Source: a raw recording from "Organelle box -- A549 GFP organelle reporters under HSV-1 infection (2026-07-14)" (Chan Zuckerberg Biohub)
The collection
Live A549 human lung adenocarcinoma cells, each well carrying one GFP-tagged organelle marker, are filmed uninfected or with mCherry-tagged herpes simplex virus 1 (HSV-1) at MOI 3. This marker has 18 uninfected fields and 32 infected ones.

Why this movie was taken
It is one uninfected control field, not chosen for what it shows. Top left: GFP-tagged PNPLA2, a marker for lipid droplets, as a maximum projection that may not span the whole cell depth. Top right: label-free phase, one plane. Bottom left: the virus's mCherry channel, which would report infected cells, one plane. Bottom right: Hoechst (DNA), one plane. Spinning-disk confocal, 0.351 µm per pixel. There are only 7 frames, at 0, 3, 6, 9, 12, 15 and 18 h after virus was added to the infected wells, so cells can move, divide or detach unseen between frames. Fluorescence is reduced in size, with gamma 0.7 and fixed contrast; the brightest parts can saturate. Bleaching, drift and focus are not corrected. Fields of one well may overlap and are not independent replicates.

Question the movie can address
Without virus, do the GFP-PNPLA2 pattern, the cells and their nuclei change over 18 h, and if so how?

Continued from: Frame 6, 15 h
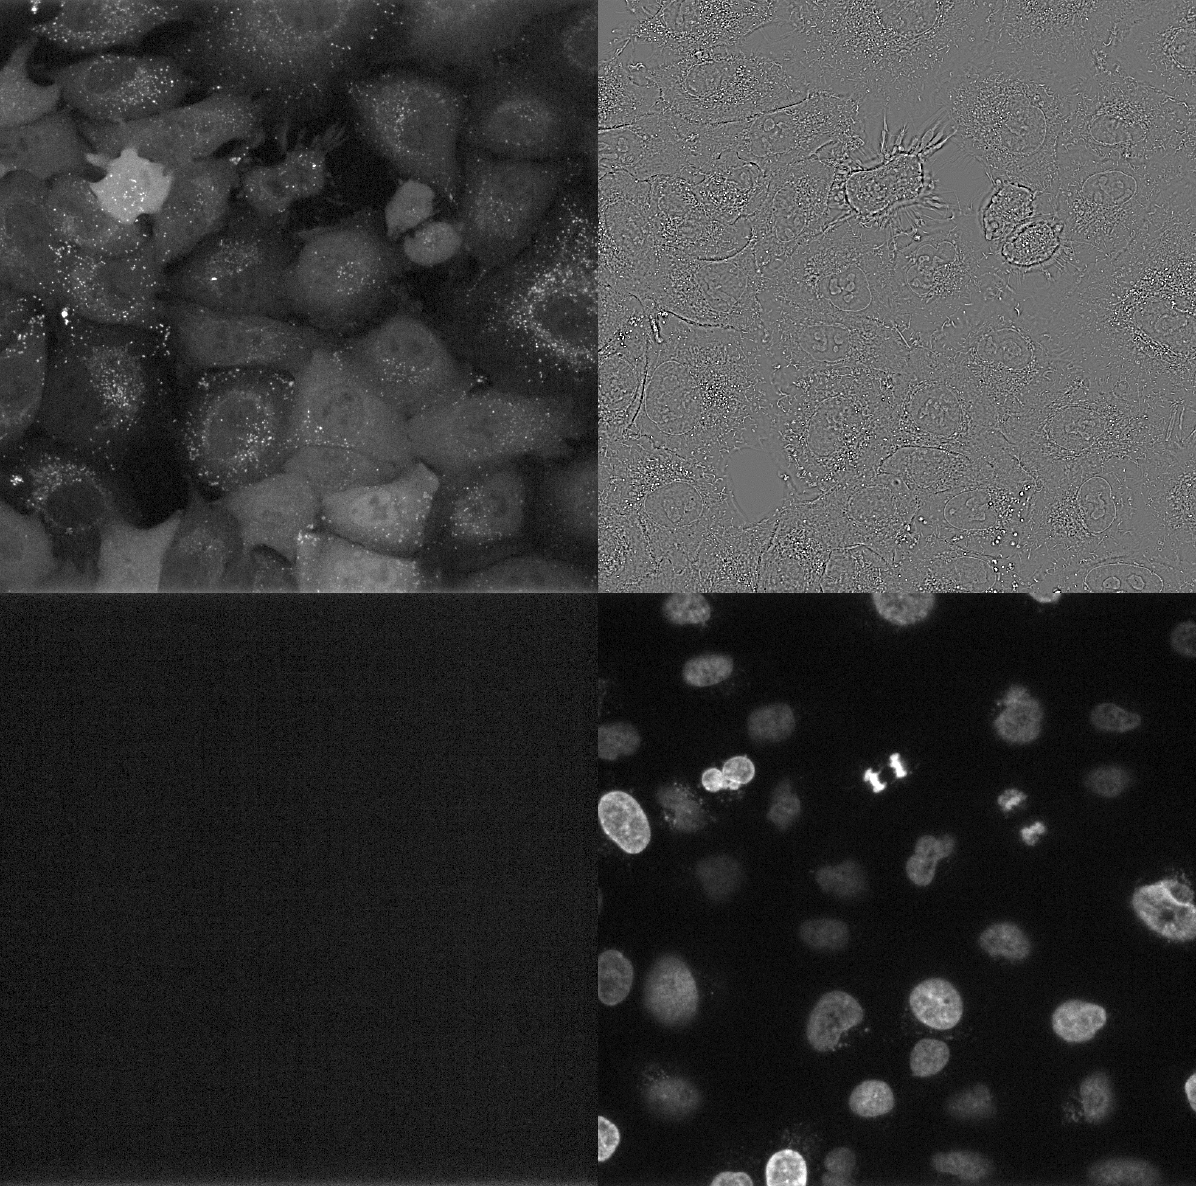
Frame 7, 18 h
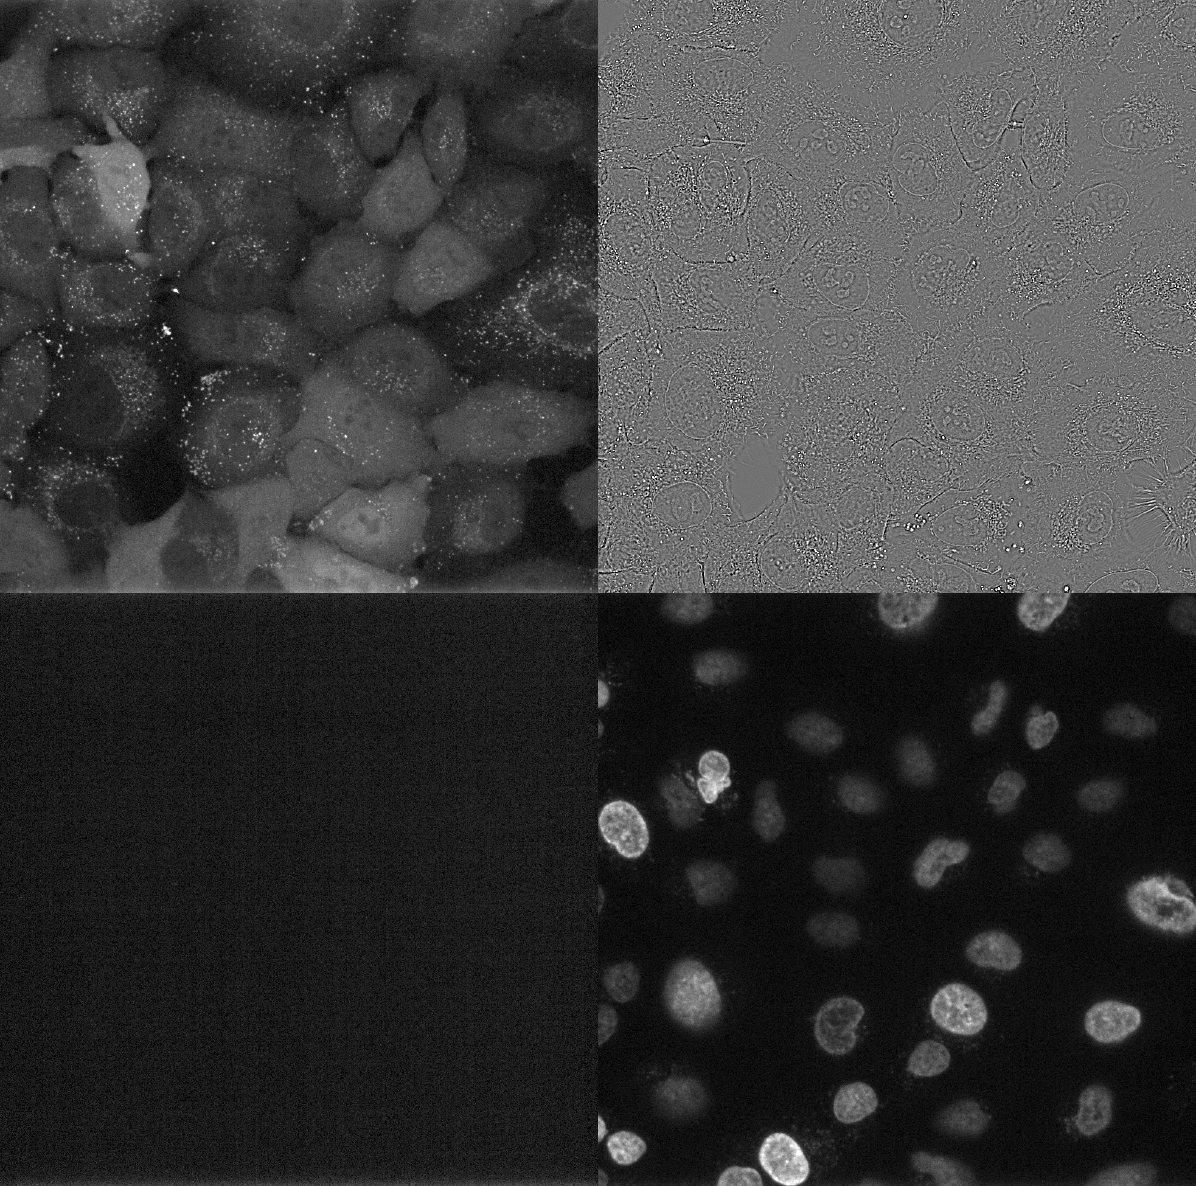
The uninfected cells have completed both 15 h divisions and re-formed the sheet: the anaphase chromosome sets are now two smooth, separate interphase nuclei, and spreading daughters have largely filled the space around them. The later pair also has decondensed nuclei and stays mostly diffuse for PNPLA2. A third, puncta-bearing cell probably divided unseen, as two smaller, misshapen nuclei now flank a narrow cleft crossed by a thin phase-dense link, possibly a midbody. The larger daughter holds more puncta, but at about the same density as its sister, as expected if droplets were shared in proportion to volume.

The cell with the abnormal nucleus has exchanged its spikes for a long process and dimmed somewhat, so its retraction was reversible and death now looks unlikely. At the right edge another cell has pulled back on retraction fibres, perhaps rounding for mitosis.

The large droplet-rich cell retains many puncta and its folded nucleus. Across the sheet, PNPLA2 has shifted since 0 h: bright puncta are down by more than half, and the punctate share of GFP has fallen from about 13% to 8%, although total GFP is only slightly lower. Puncta remain equally sharp, so focus or simple bleaching is unlikely to explain it; smaller droplets or less lipase on them would fit. mCherry is still empty, so this drift needs no virus.

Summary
PNPLA2 (ATGL) releases fatty acids from stored triglyceride, moving between droplet surfaces and a dispersed pool. Here GFP reports where it sits, not its activity. At 0 h the uninfected A549 cells form islands with open gaps, and neighbours range from mostly diffuse GFP to many puncta, probably droplets. The cells then divide, migrate and spread into a nearly closed sheet. One cell probably enters mitosis at 3 h. At 6 h and again at 15 h, an anaphase cell lies near a later pair of daughters, and three hours later their nuclei have decondensed. Other divisions are inferred from single nuclei replaced by pairs. Visible nuclei rise from about 30 to 45, although movement across the field edges contributes. Puncta gather and disperse within hours and fade over the whole field. Most dividing cells keep their punctate or diffuse pattern, but the later 6 h daughters have far fewer puncta than their mother. A strongly GFP-positive cell with an abnormal lobed nucleus, first suspected of dying, survives and repeatedly changes shape.

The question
This movie largely answers the question for one field. Without virus, cells and nuclei clearly change: open substrate shrinks from about 25% to 2% of the field, and chromosomes condense, separate and decondense (6 to 9 h and 15 to 18 h). PNPLA2 stays heterogeneous, but its pattern shifts: bright puncta fall from about 980 to 400, and the punctate share of GFP from about 13% to 8%, while total GFP drops only about 7%. Puncta stay equally sharp and the diffuse pool persists, so focus or uniform bleaching is an unlikely sole cause. Sharing between daughters alone should not lower the field total. Droplet consumption or lipase leaving droplets would fit; GFP cannot tell them apart. Two fields of another uninfected well show similar falls, a second field of this well a smaller one, so any virus effect must be judged against this drift. mCherry stays empty. Seven frames cannot give division rates.

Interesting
Chromatin lies between the separating sets at 6 h, but much less at 15 h. This suggests a lagging chromosome or bridge, perhaps reflecting tumour instability or stress from Hoechst and light. I am moderately confident. Minute-scale imaging with H2B and centromere markers, with and without Hoechst, would test it.

The large droplet-rich cell never visibly divides and has a large nucleus, cleft or folded from the first hours, with Hoechst-positive bodies beside it from 0 to 9 h. It could be polyploid or senescent, with micronuclei, though trapped dye could make the bodies. The nuclear shape is clear; the cause is a guess. DNA content, lamin, cGAS and senescence staining would help.

Some daughter pairs receive unequal puncta (9 and 12 h), while the 18 h pair has similar densities. In the 6 h anaphase cell the brightest puncta were already packed at one end, and one daughter then held over twice as many, so uneven positioning before cleavage could leave sisters with different fuel stores. My confidence is moderate for that pair, low in general. Full-depth, rapid imaging with a neutral-lipid dye could distinguish unequal inheritance from later lipolysis, with an ATGL inhibitor as a check.

